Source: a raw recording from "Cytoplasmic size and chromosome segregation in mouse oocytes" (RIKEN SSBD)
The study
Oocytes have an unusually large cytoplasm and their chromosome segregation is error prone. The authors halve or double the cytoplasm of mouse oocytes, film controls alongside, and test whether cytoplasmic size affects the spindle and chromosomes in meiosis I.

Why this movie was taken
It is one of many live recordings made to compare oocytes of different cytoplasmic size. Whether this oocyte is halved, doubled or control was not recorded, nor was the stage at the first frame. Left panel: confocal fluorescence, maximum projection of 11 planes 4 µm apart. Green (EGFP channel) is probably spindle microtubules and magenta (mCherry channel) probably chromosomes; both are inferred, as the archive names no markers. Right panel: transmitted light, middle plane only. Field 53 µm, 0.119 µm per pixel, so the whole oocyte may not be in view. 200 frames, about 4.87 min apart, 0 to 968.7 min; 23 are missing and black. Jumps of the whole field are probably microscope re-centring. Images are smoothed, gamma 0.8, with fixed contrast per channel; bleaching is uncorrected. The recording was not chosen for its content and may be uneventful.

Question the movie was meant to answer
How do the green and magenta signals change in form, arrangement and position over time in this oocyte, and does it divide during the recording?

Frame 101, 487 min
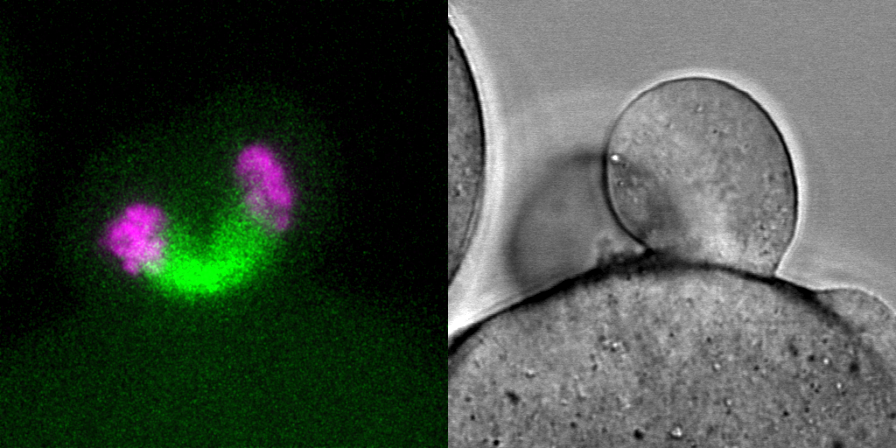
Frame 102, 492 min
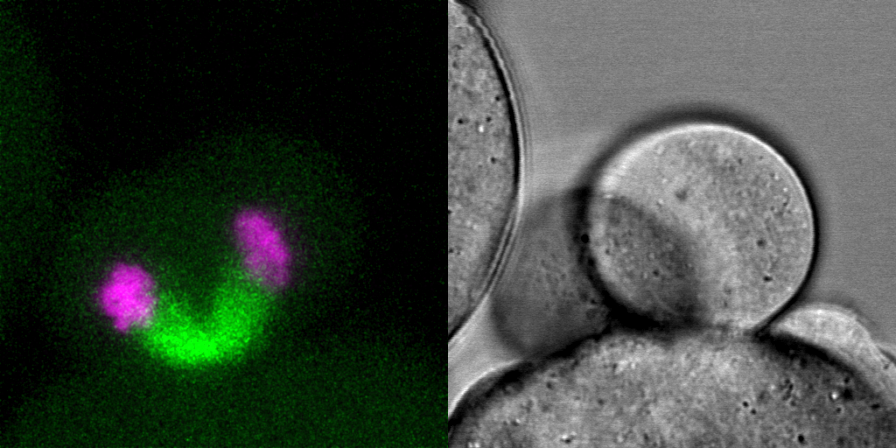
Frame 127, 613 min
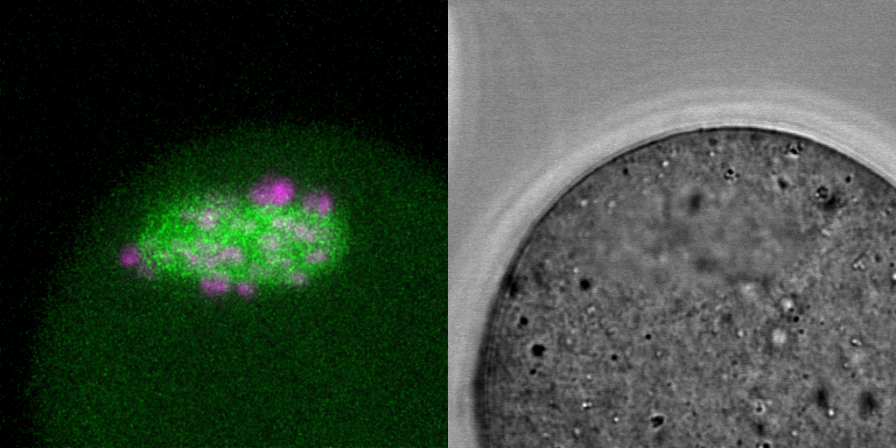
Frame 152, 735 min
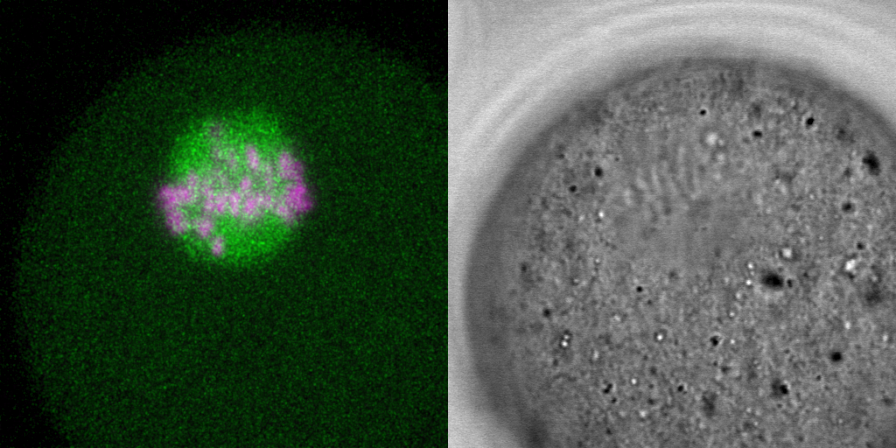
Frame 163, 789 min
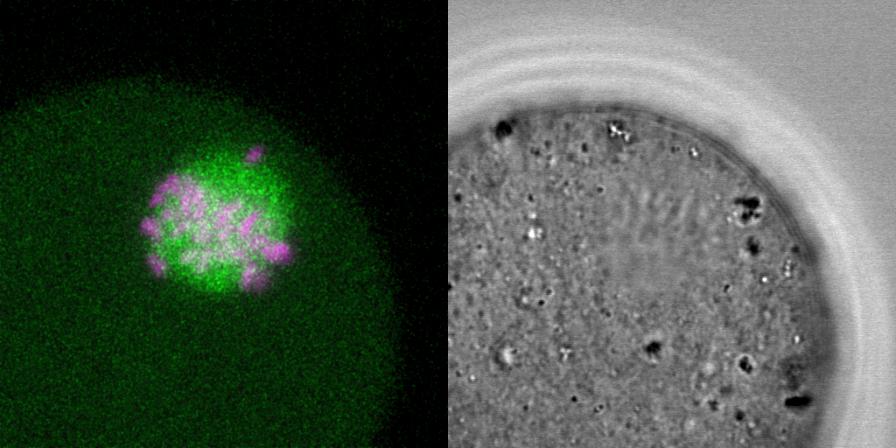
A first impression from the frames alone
Two separate microtubule masses fuse into one bipolar spindle carrying both chromosome sets. Seen: each set has its own microtubule mass at 570-574 min. The masses are continuous by 589 min, form one elongated array with scattered chromosomes at 608-613 min, and make one bipolar spindle with a main chromosome band by 672 min. Inference: crosslinking motors pooled the arrays and poles, restoring a probable two-set metaphase II-like state. The movie shows an acentriolar cell turning a failed division into one spindle rather than two, a possible route to a diploid egg.

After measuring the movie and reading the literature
Failed egg division remakes one shared spindle
In one mouse egg cell whose attempted division reversed, two separated chromosome groups, each with its own microtubule mass, came back together within about 20 minutes and ended up on one shared spindle instead of two.

This is one cell: of the three movies that reach anaphase, one reverses its division, and in that one the two chromosome sets end on a shared spindle. The tests that would settle mechanism and ploidy (pole markers, motor inhibition, chromosome spreads) cannot be made from this recording.

By 472 min the chromosomes have parted on a spindle lying along the surface. Two lobes bulge out, each with one set, joined by a bent midzone. Neither is cut off: the midzone breaks by about 565 min and the furrow has smoothed away by 584 min.

At 570 and 574 min each set holds its own green mass, with cytoplasmic level between them. Earlier profiles are unusable because the line leaves the cell. After one missing frame the masses touch; the dip is about half filled at 584 min and 90% filled at 594 min. A waisted rod of 33 by 8 µm becomes 20 by 14 µm by 672 min, with a chromosome band across it. The array later looks nearly round at times and stray chromosomes recur, so 'one bipolar spindle' holds best around 667-677 min.

Both sets appear to be there. Summed magenta keeps 82-93% of its value across contact. In the two movies with normal polar bodies it falls to 0.53 and 0.57 of the meiosis I value and spindle area to about 0.6; here they are 1.2-1.4 and 0.92-0.94. Against precision: magenta climbs to 1.9 times with no division, and blob counts peak at 36. So about 20 dyads is unlikely, but 40 is not shown.

Could the display have made it? A maximum projection can hide a gap in depth, and clipping affects magenta at f101-117. It cannot easily produce a closing gap, a waisted intermediate and one lasting outline, but there is no z-stack to check.

The interpretation goes further than the movie. Neither mass was seen to have two poles before contact, so 'four poles became two' is unproved; motors are untested. The approach from 31 to 21 µm coincides with unfolding of the furrow, so rounding may have brought the arrays together.

Two other movies divide and keep the sets apart; one does not divide. Size class and handling are unrecorded, so these are comparisons, not matched controls.

The abstract does not mention the event and the paper could not be read. Polar body retraction with polyploidy is known after Aurora kinase disruption (PMC3937256). What may be new is only the time course of merging; the most relevant paper was unavailable, so absence from print is weak evidence. This is a clear single example of a known failure.

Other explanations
(1) Projection overlap of two spindles (maximum projection, 4 µm planes). Against: gradual closing, one outline and one band for the rest of the recording while the view of the array changes; no z-stack to settle it. About 4%. (2) Switch to another oocyte at a recentring. For: large jumps, f120 black, another bright object at the corner of f113. Against: sets and furrow followed through f113-119, and f121 is still waisted with a set in each half. About 3%. (3) One set lost. Against: red sum keeps 82-93% across contact, and the ratio is 1.2-1.4 against 0.53-0.57. Under 3%. (4) Never fully separate: a residual bridge re-thickened. For: continuous midzone until about f115; only two frames test the gap. Against: both are at cytoplasm level. About 8%. (5) Passive delivery by furrow unfolding and cell rounding rather than motors: not exclusive, and likely for the approach from 30.7 to 21.1 µm, which coincides with it.

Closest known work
Nearest opened: PMC3937256 (passages). Mouse oocytes with dominant-negative Aurora C begin to extrude polar bodies, fail cytokinesis and retract them; it cites Yang 2010 for 100% polyploidy. Same: retraction with both sets kept. Differs: induced, and merging of spindles is not in the passages read. Left as possibly new: only the frame-by-frame time course of merging in one oocyte. PMC2903667 (Yang 2010, Aurora-C deficiency, cytokinesis failure and large polyploid oocytes): tried, not in the collection; may well show it. PMC4383420 (passages): formin inhibition, failed cytokinesis; cites Formin-2 papers on polyploidy and late cytokinesis (not opened). PMC8448345 (passages): meiosis II, two protrusions over a parallel spindle, one retracts; here, in meiosis I, both do. PMC7253481 (passages): MII cytoplasm supports bipolar spindle formation; GV and MII oocytes fused; same lab; no merging of two spindles in the passages read. PMC3179692 and PMC10979585 (passages): polar body mechanics and defects, no merging in them. PMC9993042, PMC3878103, PMC11099657 (keyword look): nothing relevant found.

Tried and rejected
Made unlikely, not excluded: projection overlap, switch of oocyte, loss of one set, residual bridge. Chromosome counting by blobs is too noisy for ploidy. The straight-line gap profile fails at f113-117 because the line leaves the cell. Red after anaphase drifts upward. Pole number before contact could not be measured. L33 may hold two nuclei at frames 1-10, but the second set leaves the view, so it cannot test merging. No tool calls were left for a further test after review; all ten searches were used.

